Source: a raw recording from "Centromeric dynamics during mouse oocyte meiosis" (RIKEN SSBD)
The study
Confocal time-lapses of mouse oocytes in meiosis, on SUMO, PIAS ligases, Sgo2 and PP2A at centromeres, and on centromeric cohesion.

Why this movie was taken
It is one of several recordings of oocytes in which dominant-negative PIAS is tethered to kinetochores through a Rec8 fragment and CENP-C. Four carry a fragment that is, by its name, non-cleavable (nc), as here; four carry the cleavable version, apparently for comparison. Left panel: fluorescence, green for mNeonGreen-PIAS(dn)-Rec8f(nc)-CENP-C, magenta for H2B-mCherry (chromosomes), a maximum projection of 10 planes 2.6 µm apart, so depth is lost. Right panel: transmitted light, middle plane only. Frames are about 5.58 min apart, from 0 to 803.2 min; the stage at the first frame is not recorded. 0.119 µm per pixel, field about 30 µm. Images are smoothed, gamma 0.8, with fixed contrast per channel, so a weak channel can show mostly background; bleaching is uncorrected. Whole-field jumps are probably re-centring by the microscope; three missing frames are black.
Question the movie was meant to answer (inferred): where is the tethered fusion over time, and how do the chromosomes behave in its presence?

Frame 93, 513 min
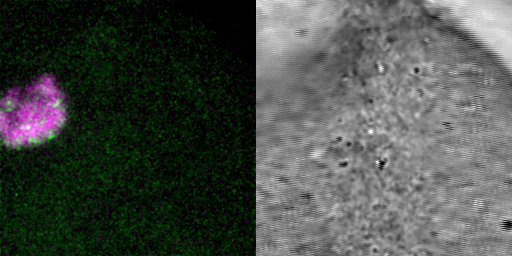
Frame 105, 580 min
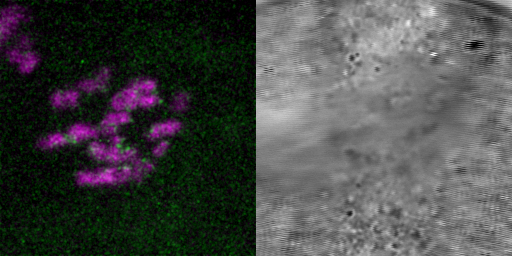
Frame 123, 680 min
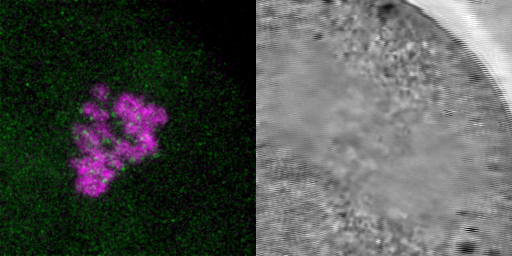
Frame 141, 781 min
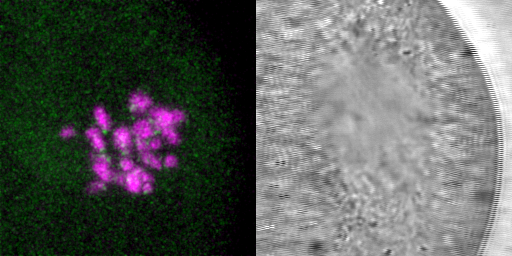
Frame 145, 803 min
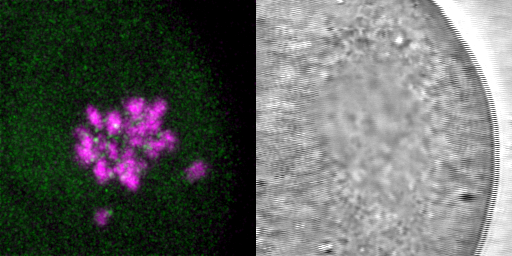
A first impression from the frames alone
Chromatid-sized bodies keep leaving the meiosis II plate for over three hours. Seen: isolated bodies lie off the group at 591, 619, 641, 664, 708, 731, 753, 775 and 803 min, and in about four of five frames from 608 min. Most were measured at about 2-3% of chromosomal H2B signal, near the 2.5% of an average chromatid. Known: normal mouse eggs hold stable attachments at metaphase II, and a single chromatid cannot biorient stably. Inference: some sisters may have separated early because tethered dominant-negative PIAS weakens centromeric cohesion or its Sgo2-PP2A protection. Faulty error correction on small intact dyads would look similar, and no untethered control was compared.

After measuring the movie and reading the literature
Small chromosome bodies wander off the meiosis-II plate
In this mouse egg small chromosome pieces keep appearing away from the second-division plate for over three hours (33 of 39 frames); they may be sisters that came apart early, but one egg with the comparison protein does the same and one with this protein hardly does, so the cause is untested.

First, what is missing: no centromere count, spread or untethered control could be run, and the available comparison went against a clean construct effect. Strays occur in 2 of 3 non-cleavable and 1 of 2 testable cleavable oocytes.

What is seen. At the second meiotic division a mouse egg normally holds 20 two-chromatid chromosomes in a plate. In this oocyte, whose kinetochores carry dominant-negative PIAS on what is by name a non-cleavable Rec8 fragment, small H2B-positive bodies lie off the plate from about 590 to 803 min. A body at least 1 um away is found in 33 of 39 frames (32-34 across thresholds), two or more in 15 of 39. Their median H2B share is 2.3%. This is recurrence; individual bodies were not tracked. Projection cannot invent the bodies, but together with threshold and saturation it can change their apparent size.

What they are. The median is near one chromatid, but 2-3% also fits the smallest dyads, and the smallest shares depend on threshold. Green foci are too weak to count. End-on plates yield 18-21 bodies, no clear excess over 20.

Other oocytes. Non-cleavable L9 strays in 49 of 55 frames. Non-cleavable L25 does so in only 10 of 40; its end-on view could hide axial strays, but this movie and L9 show strays even near end-on. Cleavable L55 holds a tight plate, 0 of 38 frames. Cleavable L36 strays in 30 of 40, with longer rods that may be dyads. In late windows about 290 min or more after anaphase I the counts are 8 of 8 here, 20 of 20, 2 of 26, 0 of 38 and 9 of 13 respectively. Cleavable L20 tests nothing.

Reading. Separated sisters in this oocyte are the leading account at about 50%; small intact dyads with unstable attachment follow at about 38%. PIAS as the cause is an inference. Persistence to about 330 min after anaphase I is unlike published normal eggs, which form stable attachments by the end of prometaphase II (PMC6680117).

Known ground. The nearest paper opened, PMC11442388, reports single chromatids at metaphase II that either oscillate between the poles or stay in the plate, so leaving is not obligatory. Rec8-depleted eggs scatter and realign chromatids over hours (PMC9858517). The probable source, Ding et al. 2018, seen only as cited, makes SUMO-dependent cohesion after anaphase I its claim. It could not be opened, so its figures are unchecked. What remains is a real event, ordinary in kind, with the caution that it does not sort cleanly by construct.

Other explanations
1. Intact small dyads, slow to align or with faulty attachment. About 38%. For: dyad-compatible shares; L36 shows longer rods (median 3.0%, aspect ratio 2.5) that are plausibly dyads, unverified; normal eggs have chromosomes up to 15 um from the centre in prometaphase II. Against: strays last to about 330 min after anaphase I, while published normal eggs form stable attachments by the end of prometaphase II and keep them; L55 is tight. A mixture with single chromatids is possible.
2. Light, handling or fusion overexpression at kinetochores, independent of PIAS activity. About 10%. For: both 160623 oocytes that could be tested stray, whichever construct. Against: on 160628, L9 strays but L55 does not. Cannot be excluded without controls.
3. Artefact or non-chromosomal debris. About 2%. Against: H2B-positive, present at three thresholds, some with a weak green focus.

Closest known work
Nearest paper opened: PMC11442388 (passages). Same: live mouse eggs, single chromatids oscillate between the poles or stay in the plate at metaphase II. Differs: singles come from Sycp3 loss and their identity is known; here it is inferred.
PMC9858517 (passages): partial Rec8 degradation, sisters separate over 3 h, about 62% of misaligned chromatids return to the equator. Same behaviour, different way of removing cohesion.
PMC12436617 (passages): cites SUMO/PIAS for cohesin maintenance after anaphase I; its own work is on separase inhibition.
PMC6680117 (passages): normal eggs; distant chromosomes in prometaphase II, stable attachments afterwards.
PMC8629431, PMC8013787 (passages): cohesin protection by other means. PMC11496499 (passages): Aurora-B SUMO sites, different question. PMC8094117 (abstract only): yeast SUMO dampens error correction.
Ding et al. 2018: not opened.
What is left as new: only that off-plate bodies recur in these particular oocytes, including one cleavable oocyte.

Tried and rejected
Blob counts of end-on plates: 18-28 bodies, not validated on a known case; no excess over 20 dyads shown. Meiosis I bivalents as size reference: they merge (10-14 bodies, not 20), so failed. Sister number from green foci: too weak. Strays under 1 um: also count plate pieces in end-on views (38 of 50 frames in L25 at 0.5 um). L55 frames 112-122: polar-body chromosomes were counted as strays in a check, so counting began at frame 124, a choice made after seeing them; by eye those frames show no distant stray beside the plate, only a small body close to it at frame 122. Clean construct contrast: looked for, not found.

